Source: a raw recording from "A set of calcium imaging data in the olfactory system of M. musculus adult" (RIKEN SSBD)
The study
In vivo two-photon GCaMP imaging of the adult mouse olfactory system, from sensory neurons to mitral/tufted cells, comparing activity during nasal airflow and during odors at several dilutions.

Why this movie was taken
It is the blank (no odor, inferred from the file name) trial of a concentration series; companion trials use mixtures containing valeraldehyde or benzaldehyde. The mouse is living and tracheotomized, with artificial sniffing, one cycle per 0.6 s (inferred). GCaMP3 (brighter when calcium rises) is in mitral/tufted cells, probably dendrites in glomeruli (inferred); no structure is labelled. Both panels show the same 509 x 24 µm strip, 0.66 µm per pixel before 3x enlargement. Top: fluorescence in gray, fixed contrast, gamma 0.8, lightly smoothed. Bottom: dF/F against the 48-53 s mean, 4 µm blur: black no change, red +30%, yellow +80%, white +150% or more, blue -25%, cyan -50%. Detector offset was not subtracted; motion and bleaching were not corrected. The 207 frames, each the mean of 3 scans, are 0.106 s apart and cover 48.0 to 69.8 s of a 73 s recording. Stimulus and breathing times are not recorded; odor onset in companion trials is inferred at about 55 s.

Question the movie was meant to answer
Without odor, does fluorescence in the strip change over time or with the sniff cycle, and if so where?

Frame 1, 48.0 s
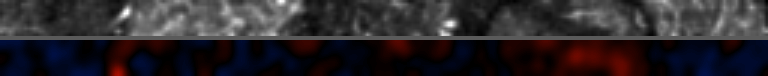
The strip crosses the olfactory bulb of a living mouse, where mitral and tufted cells, the bulb's output neurons, carry GCaMP3. Several finely textured bright patches are separated by dimmer tissue; these are probably glomeruli filled with branching apical dendrites, although no structure is labelled. In other work, sensory axons expressing one odorant receptor type converge on a glomerulus and release glutamate onto these tufts, and depolarization and spikes admit calcium, while periglomerular and other interneurons restrain the response. Sensory neurons can also respond to airflow itself, so each artificial sniff could drive some glomeruli without odor. This blank trial asks how much activity arises from airflow and ongoing circuit activity alone.

At this moment the dendrites seem to be near rest: most of the strip lies close to its own 48–53 s average. One textured patch, beside a dimmer rounded domain, is modestly above average, by roughly 8% and up to about 13% in places. Its spread across a whole patch would fit shared calcium entry in one glomerulus's dendrites, perhaps sniff-driven or spontaneous, but one frame cannot establish that. The smaller increase beside a bright spot at another patch's edge could equally be slight tissue movement. Resting brightness mixes indicator expression, dendrite density and calcium, so brighter patches are not necessarily more active.

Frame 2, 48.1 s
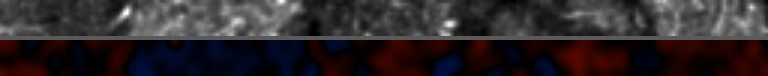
The output-neuron dendrites stay near rest, with no clear new activation over this tenth of a second. The patch that was modestly above average remains so, though its rise has weakened toward the edge near the next textured patch. That persistence would suit a small calcium rise in one glomerulus's dendrites, because GCaMP3 typically takes several hundred milliseconds to dim after calcium falls, but two frames cannot separate this from slow drift or noise.

The increase beside the bright spot has largely gone. So quick a loss is hard to explain by GCaMP3 decay and favours slight tissue movement or noise over local dendritic calcium entry. Elsewhere, the large bright patch sits slightly below its average and the patch at the far end slightly above. Glomeruli could differ in sniff phase, but shifts this faint are no larger than flicker, and the interval covers only about a sixth of a sniff cycle.

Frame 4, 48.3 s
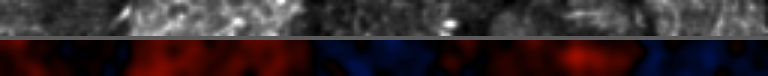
The output-neuron dendrites in the large bright patch have probably begun a shared calcium rise. The patch climbs in two steps, from slightly below its average, through average, to about 9% above. The gain fills most of the patch and stops near its border, except at a small dark gap within it that changes less. That fits dendrites in one glomerulus receiving common excitation and taking in calcium through voltage-gated channels and glutamate receptors. A sniff could supply that drive without odor, but one rise cannot show rhythm.

The patch that was already above average strengthens too, weakening the idea that it was only a fading transient. Meanwhile the dim tissue between these patches and the far-end patch dip slightly below average. Opposite signs argue against a field-wide brightness change. Inhibition, or clearance of calcium left from an earlier sniff, might contribute to the dips, though a slight focus shift or noise remains plausible.

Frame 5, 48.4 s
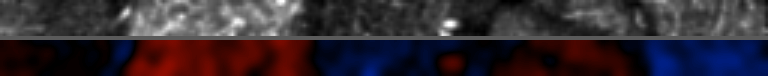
The output-neuron dendrites in the large bright patch hold their calcium rise, which is now slightly stronger and more even, reaching about 11% above average. Two successive raised frames, filling the patch to its border, strengthen the case for excitation shared across one glomerulus.

The far-end patch goes the opposite way, with its dip spreading through nearly all of it to roughly 9% below average. Its fine texture dims in place, so sideways movement is not the main cause. Its dendrites may be clearing calcium from an earlier sniff while the large patch fills, or interneurons may be restraining them. A small focus shift could also dim it.

The textured patch beside the rounded domain loses its hot spot within 0.1 s, leaving a weak rise across both. The strengthening I noted there was therefore probably mostly movement or noise. Less than one sniff has passed, so rhythm remains untested.

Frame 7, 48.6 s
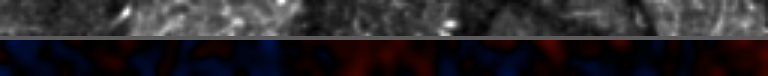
The output-neuron dendrites in the large bright patch lose their calcium signal and return to rest: the patch halves its rise and then reaches its average, all within about 0.2 s. Excitation has probably ended, leaving pumps and exchangers to clear calcium. The rise lasted about 0.3 s, which would fit inside one 0.6 s sniff.

The far-end patch stays low for one more frame, then recovers to average within 0.1 s, its far edge slightly above. Recovery could mean renewed calcium entry as a later sniff phase reaches this glomerulus, or release from inhibition.

Both patches returning from opposite sides could also reflect one small focus shift moving different dendrites in or out of the plane, though their differing time courses argue somewhat against a single shift. The large patch's fall is brisk, but GCaMP3 dims in about 0.2 s in beating heart cells [PMC4630588], so calcium clearance could produce it. A repeat at 0.6 s intervals would support sniff coupling, but breathing-linked movement could repeat too.

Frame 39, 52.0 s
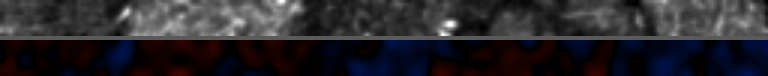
The output neurons' dendrites probably keep cycling with the artificial sniff. The large bright patch has risen about every 0.6 s since 48.4 s, so the single rise I could not call rhythmic is now periodic. Its peaks shrink from about 11% to 3% above average, so the drive or the baseline is drifting. Over the last sniff it falls from about 6% above average to 10% below, then recovers within 0.2 s to slightly above. The far-end patch runs nearly opposite here, peaking about 12% above as the large patch bottoms out. The middle domain, the dim tissue between the large patch and the bright spot, swings weakly in opposition to the large patch.

The dim tissue at the end beyond the large patch peaks slightly after the far-end patch. In other work, airflow excites sensory neurons at least partly through mechanosensation, glomeruli take different sniff phases, and mitral and tufted cells lock at different phases without odor [PMC7378796]. Such mechanisms would explain opposite timing without odor. Texture stays largely in place, arguing against sideways movement, but breathing-linked focus shifts could still contribute.

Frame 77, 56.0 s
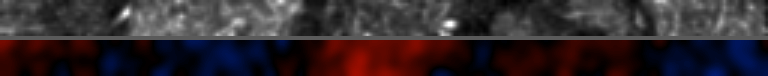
The output-neuron dendrites in the dim tissue between the large bright patch and the bright spot probably take in calcium in a new, stronger episode. Until now this domain swung only about 4% around its average, with a slightly larger rise near 55.3 s. It now climbs over about 0.3 s to roughly 15% above, 20% or more in places, stays raised for three frames and begins to ease, so I would provisionally treat it as its own glomerulus.

The large and far-end patches keep dipping and recovering at different times, so the sniff-like cycling continues. The middle domain stays high while the large patch recovers, and its texture stays in place. This makes sideways motion or one shared focus shift less likely, though a local focus change remains possible.

No odor was intended, yet the rise follows the companion trials' inferred onset; this same domain starts rising between about 55.2 and 56.0 s in three of those trials. Valve-related airflow, residual odor or spontaneous network excitation could have driven it, and timing alone cannot choose. Whether it outlasts several sniffs will show if this is a sustained response or one larger sniff-linked transient.

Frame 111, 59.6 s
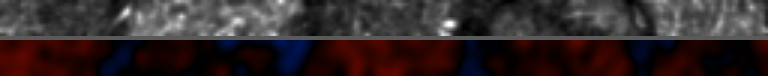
The output-neuron dendrites in the middle domain have stayed in a raised, sniff-carved calcium state for more than six sniffs. Each sniff lifts the domain, to about 18% above average near 56.5 s and about 10% by now, and between sniffs the signal falls to near or a little above average. Excitation therefore probably recurs with each sniff, with calcium largely but not always fully cleared between. The response is sustained, not one larger transient, and its slow decline could be receptor adaptation or growing inhibition. Residual odor or airflow from a valve would explain its start near the companion odor onset, but neither was recorded.

The large bright patch is lowest as the middle domain peaks, and the dim tissue beyond it and the far-end patch dip at other times. In other work, glomeruli prefer different sniff phases, through input timing and inhibition. The large patch recovers only to about average, but its peaks had already shrunk from about 11% near 48.4 s to about 3% near 52 s, so this episode did not start the decline. Its border with the middle domain stays below average throughout the cycle, which also fits a slight tissue or focus shift; bleaching is uncorrected too.

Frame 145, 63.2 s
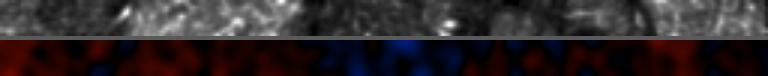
The output-neuron dendrites in the middle domain have left their raised calcium state, and those in the large bright patch have regained a strong sniff-like rise. The middle domain pulsed to about 13% above average near 60.7 s, reached only 5% on the next sniff, and has since swung weakly around or just below its average. Its sustained episode lasted a little over 5 s, about nine sniffs, and ended near 61 s, just before this domain's responses fade in most of the compared companion trials. That match at both ends favours an airflow change or trace odor over a random burst, although no valve signal was recorded.

After two weak sniffs, the large patch climbs over about 0.3 s from roughly 12% below average to 13% above, and to 20% in places, including its border with the middle domain. It returns to average within another 0.2 s. Bleaching therefore cannot account for its weak peak near 59.6 s, and any adaptation or added inhibition must have been reversible. Interneurons linking glomeruli could weaken one as another strengthens, but a slow, reversible focus shift could produce the same exchange.

The far-end patch still dips as the large patch peaks, so their different timing persists without intended odor, although breathing-linked movement could still contribute.

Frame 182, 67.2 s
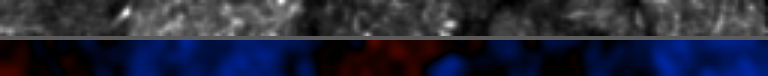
The output-neuron dendrites still cycle at the sniff rate without intended odor, but the strength of each domain's response varies from sniff to sniff. The middle domain rises about 4% as the large bright patch dips, the dim tissue beyond the large patch then reaches about 9%, and over 20% in small areas, and the large patch recovers last, to only slightly above average. About 0.6 s later the middle domain rises again as the large patch dips. This is the same small oscillation it had before 55 s: its raised state has ended, but its sniff rhythm has not.

The far-end patch now barely regains average before falling over about 0.3 s to about 16% below, deeper than near 48 s. Weaker excitation or stronger interneuron inhibition could lower its calcium, while bleaching or drift could lower its baseline.

The bright spot dims each time the middle domain brightens, because it keeps nearly the large patch's timing. In a companion valeraldehyde trial it switches on and off with the large patch, so it is probably a cell body or process of a neuron tied to that glomerulus. Its rhythm therefore need not be breathing-linked focus movement, and the staggered timing still suits glomeruli driven at different sniff phases.

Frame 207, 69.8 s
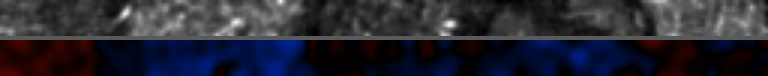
The output-neuron dendrites keep cycling with the artificial sniff to the end of the movie, and the order of domains holds. Over the last 0.6 s, the dim tissue beyond the large bright patch falls from about 6% above average as the large patch recovers, then the far-end patch dips. The large patch dips next while the middle domain weakly rises, and the far-end patch and dim tissue recover last. This recurring stagger fits glomeruli driven by airflow at different sniff phases, shaped by inhibition.

Response strength still varies: the dim tissue misses a rise near 68.0 s, sinking for about 0.7 s while the far-end patch keeps cycling, and the large patch recovers only to average. The far-end patch peaks about 9% above average near 68.6 s, so bleaching cannot explain its weak recovery near 67 s. The rounded domain and its textured neighbour stay about 5% low with little rhythm; they drift together, and in companion odor trials they respond as one, so they may share a glomerulus.

The far-end patch's last fall takes about 0.2 s, which GCaMP3 could follow. In companion trials, a patch whose signal is suppressed after odor loses most of its rhythm while its neighbours keep theirs, which movement of the whole tissue would not do. The sniff rhythm without intended odor is therefore clear and probably mainly calcium, though some breathing-linked focus movement cannot be excluded.

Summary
Olfactory sensory neurons excite mitral and tufted cell dendrites in glomeruli, and calcium entry there brightens GCaMP3. Airflow alone can excite some sensory neurons in other work [PMC7378796], and interneurons shape the output.

Here the probable glomeruli rose and fell every 0.60 s, the artificial sniff period, without intended odor. The average swing was about 6–7% either side of the mean in the large bright and far-end patches and about 3% in the middle domain and the dim tissue beyond the large patch. The order was steady: the middle domain peaked first, nearly opposite the large patch, then the far-end patch, the dim tissue and the large patch. The middle domain also had one sustained episode, from about 55.8 to 61 s: each of about nine sniffs lifted it, to 18% at most, and its mean stood about 9% above average. It then returned to weak cycling. The large patch's peaks shrank from about 11% at 48.4 s to 3% near 52 s, reached 13% just before 63 s, and stayed at or below average after about 67.5 s. The rhythm is probably mainly calcium: in companion odor trials a suppressed glomerulus loses most of its rhythm while its neighbours keep theirs. The bright spot follows the large patch and probably belongs to a neuron of that glomerulus.

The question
Mostly answered. Without intended odor, fluorescence changes with the sniff period throughout, in the large patch, the far-end patch, the middle domain and the dim tissue beyond the large patch, and weakly in the bright spot. The rounded domain and its textured neighbour mostly drift slowly together, although they cycle clearly before odor in three companion trials. One change over time stands out: the middle domain's raised state, which begins near the companion odor onset and ends slightly before most of its companion responses there. So this blank may not be a pure no-stimulus control for that glomerulus. Sniff coupling is inferred, because breathing times are missing. Focus movement was not measured and may add a little; sideways movement at the sniff rate was below about 0.1 µm.

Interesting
1. Domains kept a staggered order for the whole movie: relative to the large patch, the middle domain led by about 0.26 s, the far-end patch by 0.2 s and the dim tissue by 0.13 s, with a similar order before odor in three companion trials. Glomeruli may receive airflow drive at different phases, or contain different mixes of mitral and tufted cells. I am confident of the stagger, less of its cause. Recording the sniff signal with a calcium-insensitive red marker would separate calcium from focus shifts; changing airflow would test mechanical drive.

2. The middle domain's episode matched the companion odor period closely. Trace odor left in the line or a valve-linked airflow change could excite one sensitive glomerulus; a chance change in brain state is less likely but not excluded. The episode is clear, its cause is not. Repeated blanks with the valve disabled, or with fresh tubing, would separate these.

3. The large patch's peaks varied over seconds: strong at 48 s, weak by 52 s, strongest just before 63 s, then low. Brain state, reversible inhibition or slow drift could do this; bleaching alone cannot. The variation is clear; its cause is not. Repeated blanks with recorded cortical state and focus tracking would help.

